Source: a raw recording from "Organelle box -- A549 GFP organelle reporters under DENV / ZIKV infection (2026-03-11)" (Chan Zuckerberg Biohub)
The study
Live A549 human lung adenocarcinoma cells, each well carrying one GFP-tagged organelle marker, were imaged in 3D every 6 h on a spinning-disk confocal, with dengue virus, with Zika virus or uninfected (two replicate wells).

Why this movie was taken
It is one of 9 fields from dengue well C3 with this marker, in a collection that allows organelles to be compared across infection conditions; it was not chosen for what it shows. Left panel: GFP-tagged PNPLA2, a marker for lipid droplets, as a maximum projection that may not span the cells' whole depth; gamma 0.7, fixed contrast, brightest parts can saturate. Right panel: label-free phase of the same field, one plane, reconstructed from brightfield. There are 4 frames, at 0, 6, 12 and 18 h after the first; filming began a few hours after virus was added (exact delay and dose not given). Scale 0.353 µm per pixel. No channel reports which cells are infected. Cells can move, divide or detach unseen between frames. No correction for bleaching, drift or focus was added, and fields of one well may overlap.

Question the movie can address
In a dengue-exposed well, do the PNPLA2-GFP signal and the number, shape and appearance of the cells change over 18 h, and if so how?

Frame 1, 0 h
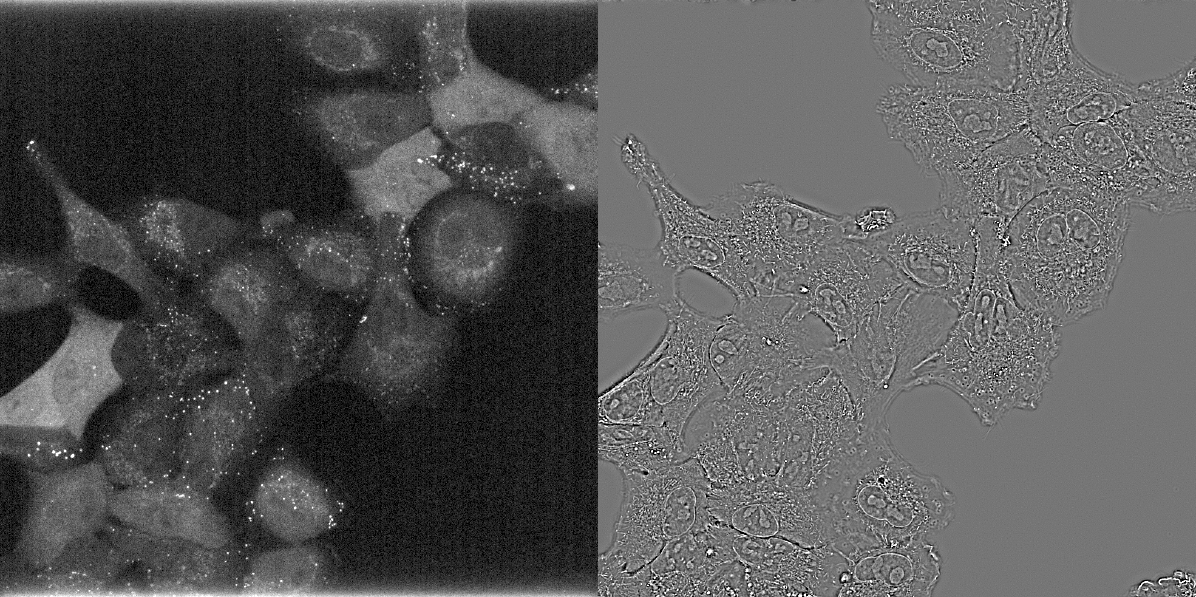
These A549 cells store surplus fatty acid as triglyceride in lipid droplets that bud from the ER. PNPLA2 (also called ATGL) binds the droplet surface and makes the first cut in triglyceride, releasing fatty acid for oxidation, membrane synthesis and signalling. PNPLA2-GFP therefore reports where the lipase sits, not lipid content or enzyme activity. In other work, dengue replicates on remodelled ER, and its capsid protein binds droplets, which rose about threefold in infected BHK cells [PMC2760139]; infection can also trigger lipophagy that depletes droplets and feeds β-oxidation [PMC8175637]. Droplets could thus be gained, consumed or redistributed here over 18 h.

At this first time point, hours after virus addition, the cells look healthy: they lie spread in connected islands beside open substrate, with clear nuclei and nucleoli in phase. One island edge folds up into a compact crest that carries dim cytoplasmic haze, probably a membrane ruffle on a motile margin.

The lipase is distributed unevenly. Many cells carry it on small puncta, probably droplets, around the nucleus or strung along cell margins, over a dim cytoplasmic haze. A few hold a bright, diffuse pool with few puncta, perhaps because they express more protein than their droplets can bind. One large cell with two abutting nuclei concentrates a haze around them, brightest in an arc on one side, possibly ER or clustered droplets. This variety need not reflect infection, since infected cells are unmarked.

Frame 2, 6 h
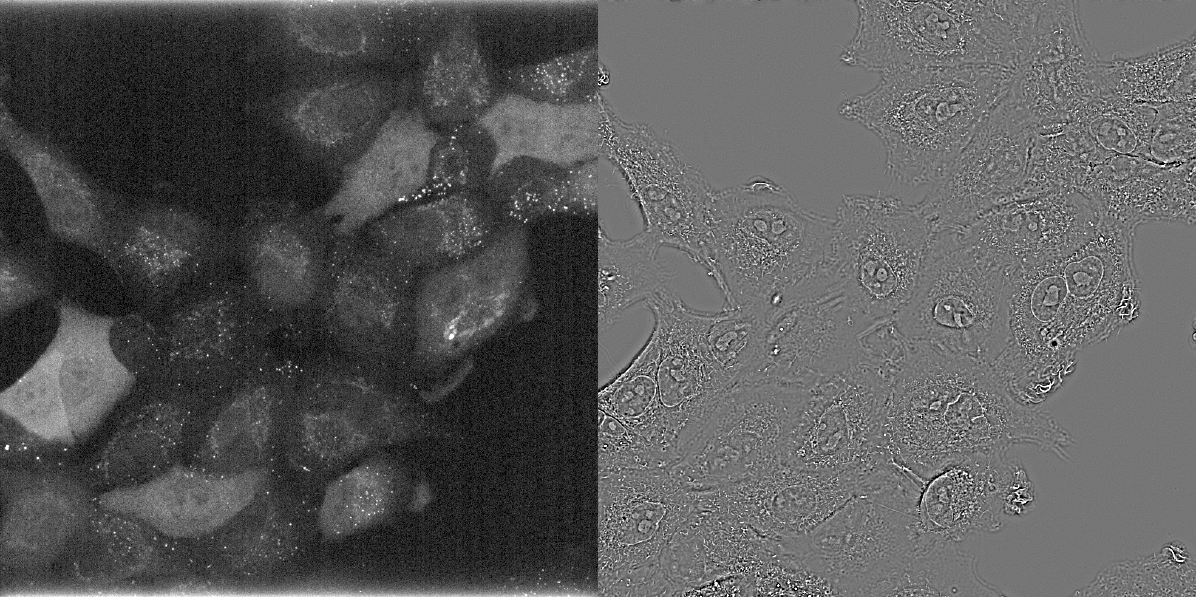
The monolayer stays alive and motile over these 6 h, with no widespread rounding or loss and with clear nuclei and nucleoli in most cells. The cells rearrange within their islands, and some edges push into open substrate. Crests of folded membrane carrying only dim haze stand on several free margins, including two beside the large binucleate cell, and are best read as ruffles on motile edges. One lower cell looks more compact and sharply outlined on one side, with such a crest at its outer edge; its nucleus stays visible, so partial retraction fits better than death.

The lipase shifts in a cell-specific way. The large binucleate cell keeps both nuclei, and its perinuclear arc has strengthened into a bright, reticulated cluster beside them. The cluster covers roughly 1.7 times the area it did at 0 h, while the surrounding haze is unchanged. Clustered droplets, ER or a lysosome-rich region could each produce this; virus-remodelled ER is possible but untested. Marginal puncta thin out in the left and lower parts of the island, while the upper-right cells keep dense groups. Droplet consumption, lipase release, cell movement or focus could explain that loss. Bright, diffuse cells persist, which supports stable differences in expression.

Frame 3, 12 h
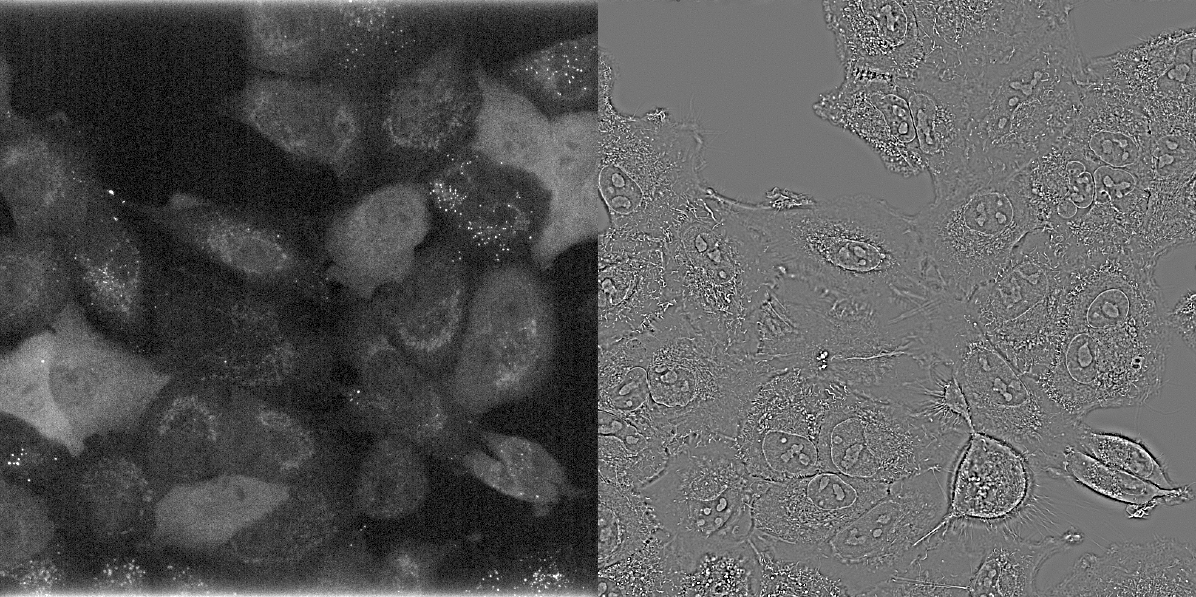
The main population change is a loss of lipase from bright puncta: these fall by about 40% across the field, most clearly in the lower left island, while the diffuse haze holds up. That favours the lipase leaving droplets or droplets shrinking over general bleaching, though focus and cell exchange could add. Several cells now show only dim perinuclear arcs, possibly ER, while an upper-right cell with a lobed nucleus keeps crisp puncta. Without an infection label, the loss cannot be assigned to dengue.

The cells keep spreading and moving, with no sign of widespread virus-induced death. They have closed gaps at the left of the island and pushed into the open substrate at the lower right, and most nuclei and nucleoli stay clear. The compact cell at 6 h probably divided: two slender, closely apposed cells now lie nearby with similar PNPLA2 haze and puncta. That makes preparation for division a better reading of its shape than injury, though the division itself fell between frames. A neighbouring cell has drawn in its body, leaving fine retraction fibres and two long tails on the substrate. It shows no outlined nucleus, so mitotic rounding fits, but detachment or stress could look the same.

The binucleate cell's bright PNPLA2 cluster has broken up into fainter patches beside its nuclei, covering about a third of the area at 6 h, so the concentration was temporary. Its haze has barely dimmed, so the lipase or its membranes probably dispersed, or droplets shrank.

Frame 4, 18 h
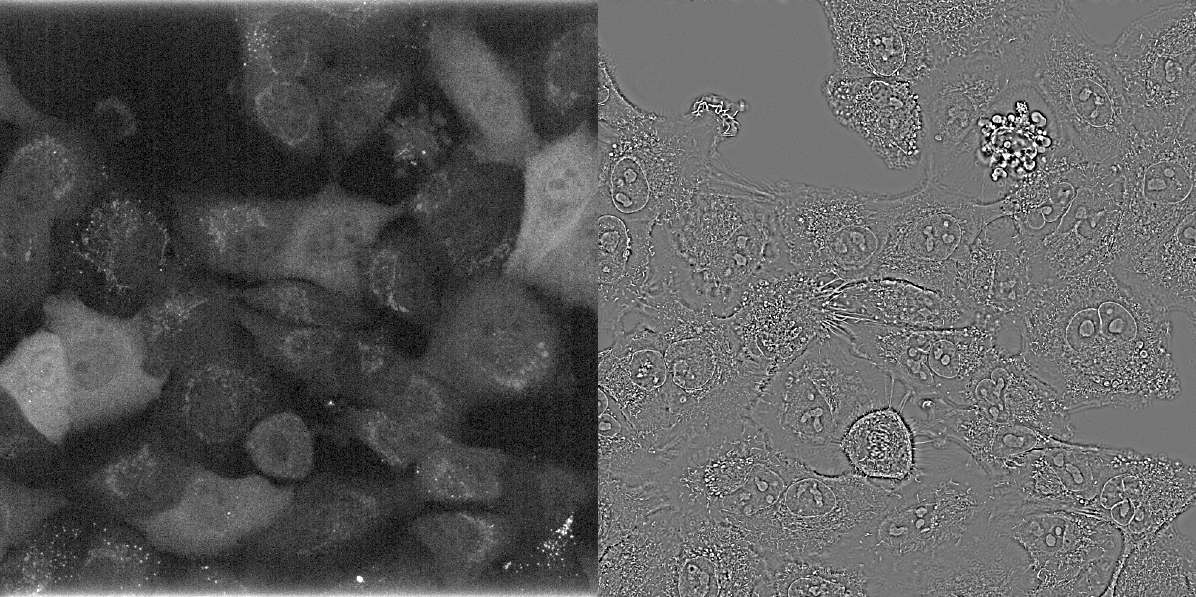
One cell is now probably dying by apoptosis: in the upper right, it has rounded into a cluster of blebs and retains dim PNPLA2-GFP with a few bright puncta. Dengue can kill some A549 cells [PMC3817122], but uninfected cultures also lose occasional cells. Its neighbours remain spread with clear nuclei and nucleoli, and cells bridge more of the upper gap, so widespread death is still absent.

The drawn-in cell is no longer at its earlier site. It may have divided and respread, or it may be the rounded cell now about 40 µm to its left; staying rounded for 6 h would argue against ordinary mitosis. The rounded cell shows no outlined nucleus and excludes lipase from its centre, where chromosomes or a nucleus may lie, so mitosis remains open.

The loss of bright puncta continues, by about a third in this interval, and now reaches the upper right. The cell there with crisp puncta, recognisable by its lobed nucleus and close neighbour nucleus, now shows mainly faint arcs. Haze has not fallen across the field and the remaining puncta are as sharp as before, so droplet consumption or lipase release is more likely than bleaching or defocus. The binucleate cell carries PNPLA2 on rounded bodies in a peripheral arc, perhaps enlarged droplets or lysosomes. Dense puncta persist near the lower edge and diffuse pools elsewhere, so the trend is shared by many cells but not all, and its link to dengue is untested here.

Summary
A549 cells store triglyceride in lipid droplets, and PNPLA2 acts at the droplet surface to release fatty acid. PNPLA2-GFP shows where the lipase sits, not how much lipid is present or broken down. At 0 h, many cells carried it on puncta around nuclei or along margins, a few held bright, diffuse pools, and a large binucleate cell held a perinuclear arc. By 6 h, cells had rearranged, marginal puncta had thinned at the left and lower part of the island, and the binucleate cell had concentrated the lipase beside its nuclei. By 12 h, that cluster had dispersed, bright puncta had fallen steeply in the lower island, one cell had drawn in on retraction fibres, and two slender, closely apposed cells suggested a recent division. By 18 h, puncta had also faded in the upper right, cells bridged more open substrate, one had blebbed in probable apoptosis, and another was compact and rounded. Most others remained spread with clear nuclei.

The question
Yes for change, no for cause. Bright PNPLA2 puncta fell step by step, from about 410 at 0 h to 340, 190 and 130 at 18 h, while the diffuse signal held nearly steady and puncta stayed sharp, so bleaching or defocus alone is unlikely. Lipase therefore probably left droplets, or droplets shrank; some cells kept dense puncta. Two other fields of the same dengue well ended at about 40% and 57% of their starting count (32% here), against 72%, 80% and 110% in three fields from two uninfected wells. This fits droplet loss by dengue lipophagy reported elsewhere [PMC8175637], but it is one dengue well without infection labels, and per cell area the count also fell in uninfected fields, so the link is only suggestive. Cell cover rose from about 70% to over 90% of the field, and visible nuclei from about 30 to 40 by eye, through division, migration or both; uninfected fields filled in similarly. Most cells keep a normal spread shape. Isolated rounding on retraction fibres also occurs uninfected, and the one clear blebbing cell cannot be assigned to dengue.

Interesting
1. Bright, diffuse PNPLA2 cells recur in adjacent groups, at the left and upper right, from 0 to 18 h. Sisters may inherit high expression that exceeds droplet binding capacity, or cleaved GFP may be diffusing freely. Persistence is fairly certain, the cause is not. Lineage tracking, oleate loading and a GFP immunoblot would test this.

2. The binucleate cell's lipase goes from perinuclear haze with an arc (0 h) to bright cluster (6 h), patches (12 h) and peripheral rounded bodies (18 h), while its haze stays nearly constant. Droplets may cluster and then disperse, or lysosomes may take up the lipase. Confidence is high for the sequence, low for the mechanism. Frequent imaging with neutral-lipid, LAMP1 and dengue NS3 labels would distinguish these.

3. The drawn-in cell at 12 h and the rounded cell at 18 h could be one cell delayed in mitosis or detaching under stress, or two different cells. Neither shows an outlined nucleus, which favours mitosis. Confidence is low. Imaging every 10 min with a chromatin marker and a caspase reporter, in infected and uninfected wells, would decide.

